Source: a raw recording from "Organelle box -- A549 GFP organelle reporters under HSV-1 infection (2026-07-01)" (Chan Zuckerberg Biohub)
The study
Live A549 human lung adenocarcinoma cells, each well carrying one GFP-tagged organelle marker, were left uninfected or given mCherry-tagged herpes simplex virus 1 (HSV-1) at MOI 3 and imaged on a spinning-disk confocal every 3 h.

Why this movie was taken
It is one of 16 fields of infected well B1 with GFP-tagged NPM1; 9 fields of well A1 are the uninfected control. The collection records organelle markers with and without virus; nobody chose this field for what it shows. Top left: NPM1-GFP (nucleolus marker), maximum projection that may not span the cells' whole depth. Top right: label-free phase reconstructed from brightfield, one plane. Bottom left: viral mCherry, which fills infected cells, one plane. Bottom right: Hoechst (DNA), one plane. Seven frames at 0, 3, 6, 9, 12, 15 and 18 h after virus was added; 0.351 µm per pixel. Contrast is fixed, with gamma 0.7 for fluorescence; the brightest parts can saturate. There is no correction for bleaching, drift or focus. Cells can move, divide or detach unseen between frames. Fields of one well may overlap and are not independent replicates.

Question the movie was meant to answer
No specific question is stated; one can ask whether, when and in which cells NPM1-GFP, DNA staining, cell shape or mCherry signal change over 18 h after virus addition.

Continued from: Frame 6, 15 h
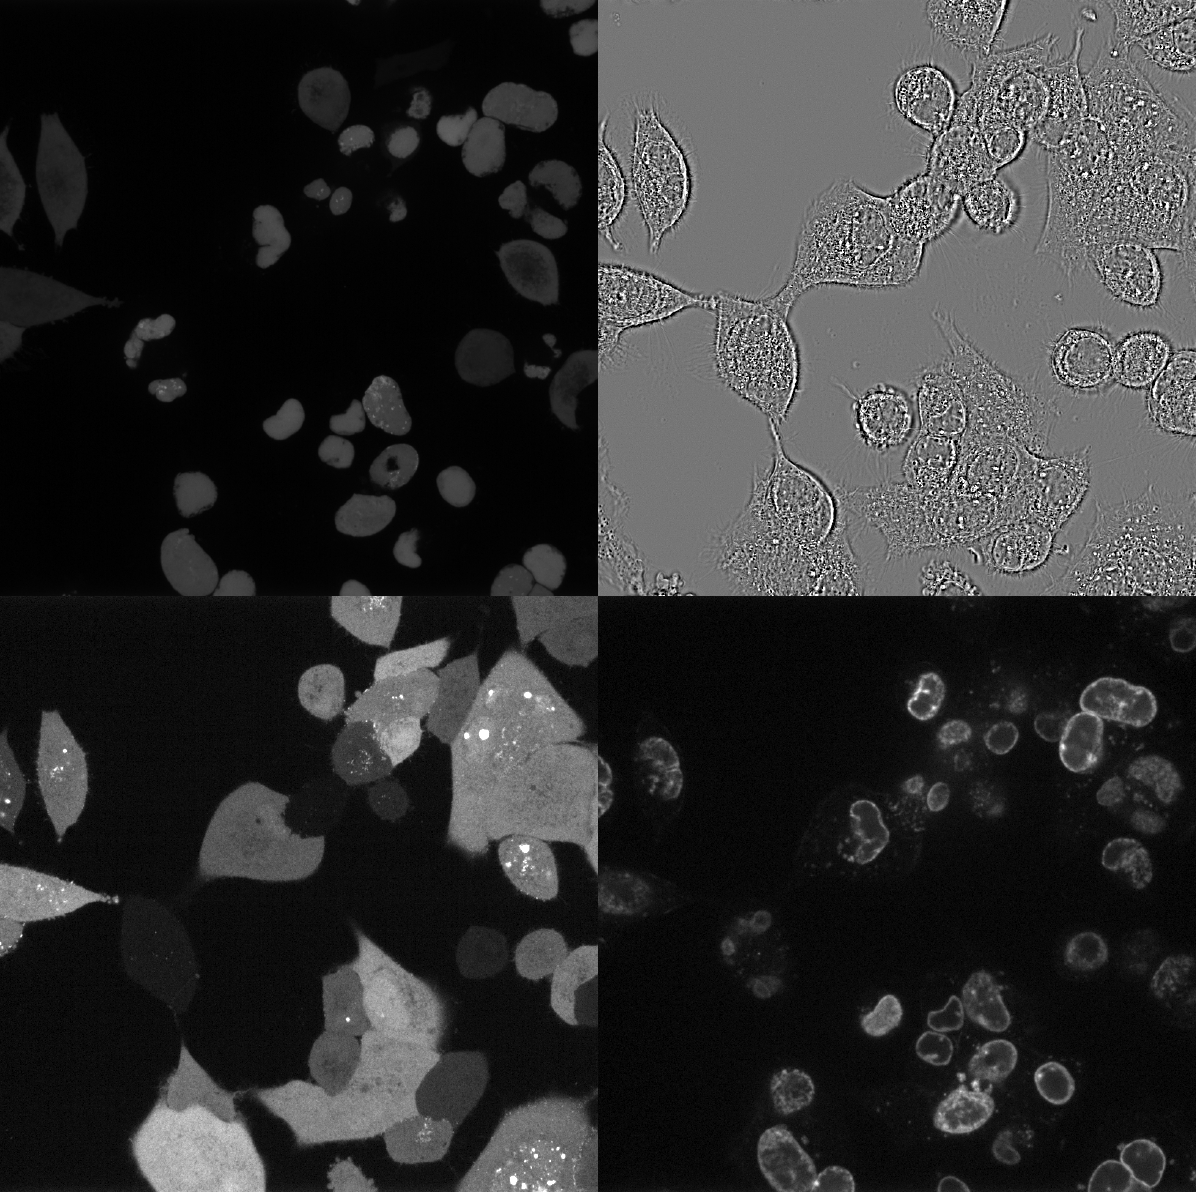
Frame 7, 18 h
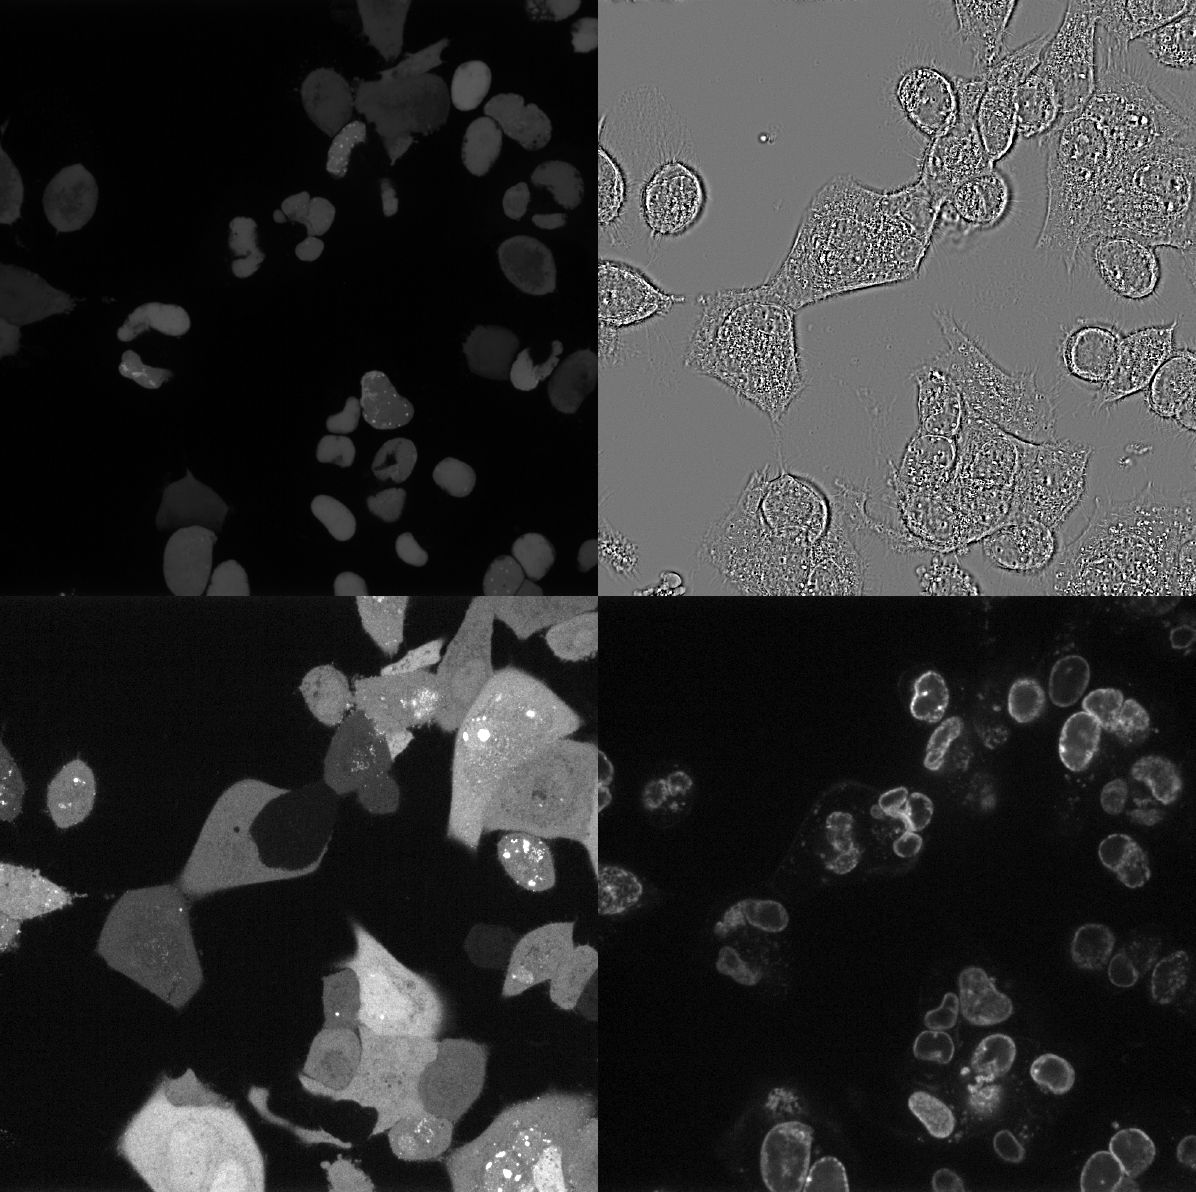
Infection is now reaching its late stage unevenly: some nuclei stop retaining NPM1 while others hold. In the small positive cell above the very bright one low in the field, NPM1-GFP has moved from a compact nucleus into the whole cytoplasm, as the nuclear Hoechst signal becomes a clumped patch without a clear outline. This fits a failing nuclear envelope, although Hoechst does not report the envelope directly. The bright neighbour keeps a Hoechst rim and nuclear NPM1 despite about twice the mCherry. NPM1 also newly fills cells in the upper cluster.

The two-nucleus cell has gained mCherry about fivefold; its upper nucleus has nearly even NPM1, the lower one retains a few foci. This strengthens the viral explanation for the late nucleolar loss.

Rounding is not one-way: this cell has flattened, while the spindle-shaped cell has contracted. The multilobed cell, beside a brighter neighbour, has also spread. It looks dark only by comparison: its weak mCherry has kept rising, and its nuclear bodies now have Hoechst rims and mostly even NPM1, so it is probably infected late. The persistently mCherry-dark cell probably now lies among the large positive cells of the lower island, where it leaves a dark gap in their mCherry. Its nucleus keeps even NPM1 and no Hoechst rim, so stalled infection or stress remains possible there.

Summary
NPM1 normally concentrates in nucleoli through its role in ribosome assembly. At 0 h, A549 cells held bright, compact nucleoli; by 3 h, NPM1 was dispersing or fragmenting in many nuclei, before any mCherry was detectable, and its nucleolar contrast fell from about 4.7 to 1.2 by 18 h. In two uninfected fields that contrast stayed between about 4.2 and 5. HSV-1 is known to redistribute NPM1 (B23), partly through its UL24 protein (PMC3019417); this movie doesn't identify the viral factor. Viral expression appeared faintly at 6 h, strengthened by 9 h and reached nearly every cell by 15 h. From 9 h, Hoechst increasingly formed rims around dark interiors, consistent with viral replication compartments pushing chromatin outward (PMC6832731). Meanwhile the sheet split into islands and rounded cells with retraction fibres, although some cells later flattened; uninfected sheets grew to cover their fields. Late nucleoli also broke down: two probable daughters of one division each lost dense nucleoli in the interval when mCherry became clear, by 12 h in one and 15 h in the other. From 12 h, NPM1 filled the cytoplasm of a growing subset, about three cells at 12 h and at least eight at 15 h. Patchy or clumped Hoechst in some suggests failing nuclear envelopes, but others kept regular rims, and some strongly infected cells retained nuclear NPM1 at 18 h.

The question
Largely answered. All four features change: NPM1 from 3 h, cell shape in a few cells by 3 h and broadly by 6 to 9 h, mCherry from 6 h and chromatin rims from 9 h. Most cells are affected, but in no single order. Two uninfected fields show no comparable loss of nucleoli, reporter signal, marked rims or sheet retraction, and two other infected fields repeat the NPM1 loss, including its start by 3 h. This links even the earliest dispersal to the infected well and makes dye or light stress unlikely as the sole cause. It still doesn't show which viral step acts, or whether each mCherry-dark cell carries virus, and each condition is a single well. Three-hour gaps leave some cell identities uncertain, and bleaching prevents firm conclusions about NPM1 amount.

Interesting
1. A mCherry-dark cell has nearly uniform NPM1 by 3 to 6 h and, if correctly followed into the lower island, still lacks clear mCherry and a Hoechst rim at 18 h. Uninfected cells rarely look like this, so it may hold a stalled infection or respond to its neighbours. Confidence: moderate for the pattern, low for its cause. Test: stain for ICP4 and ICP8, and measure rRNA synthesis.

2. Nuclear NPM1 retention fails without following mCherry level: a weakly positive round cell fails by 12 h, and a small positive cell by 18 h beside one with about twice its mCherry that holds. HSV-1 is known to impair nuclear pores and the envelope (PMC6584977); lamina damage or cell state may set this threshold. Confidence: high for the difference, low to moderate for envelope leakage. Test: image lamin and an inert nuclear reporter every few minutes.

3. Two probable sister nuclei rebuilt dense nucleoli after a faulty division, then lost them about three hours apart, each as mCherry appeared. The later one shares a cell outline with an unrelated nucleus, perhaps by fusion or overlap. Recent mitosis alone therefore doesn't set the delay. Confidence: moderate for the timing, low for lineage and fusion. Test: track membranes and nuclei at short intervals.

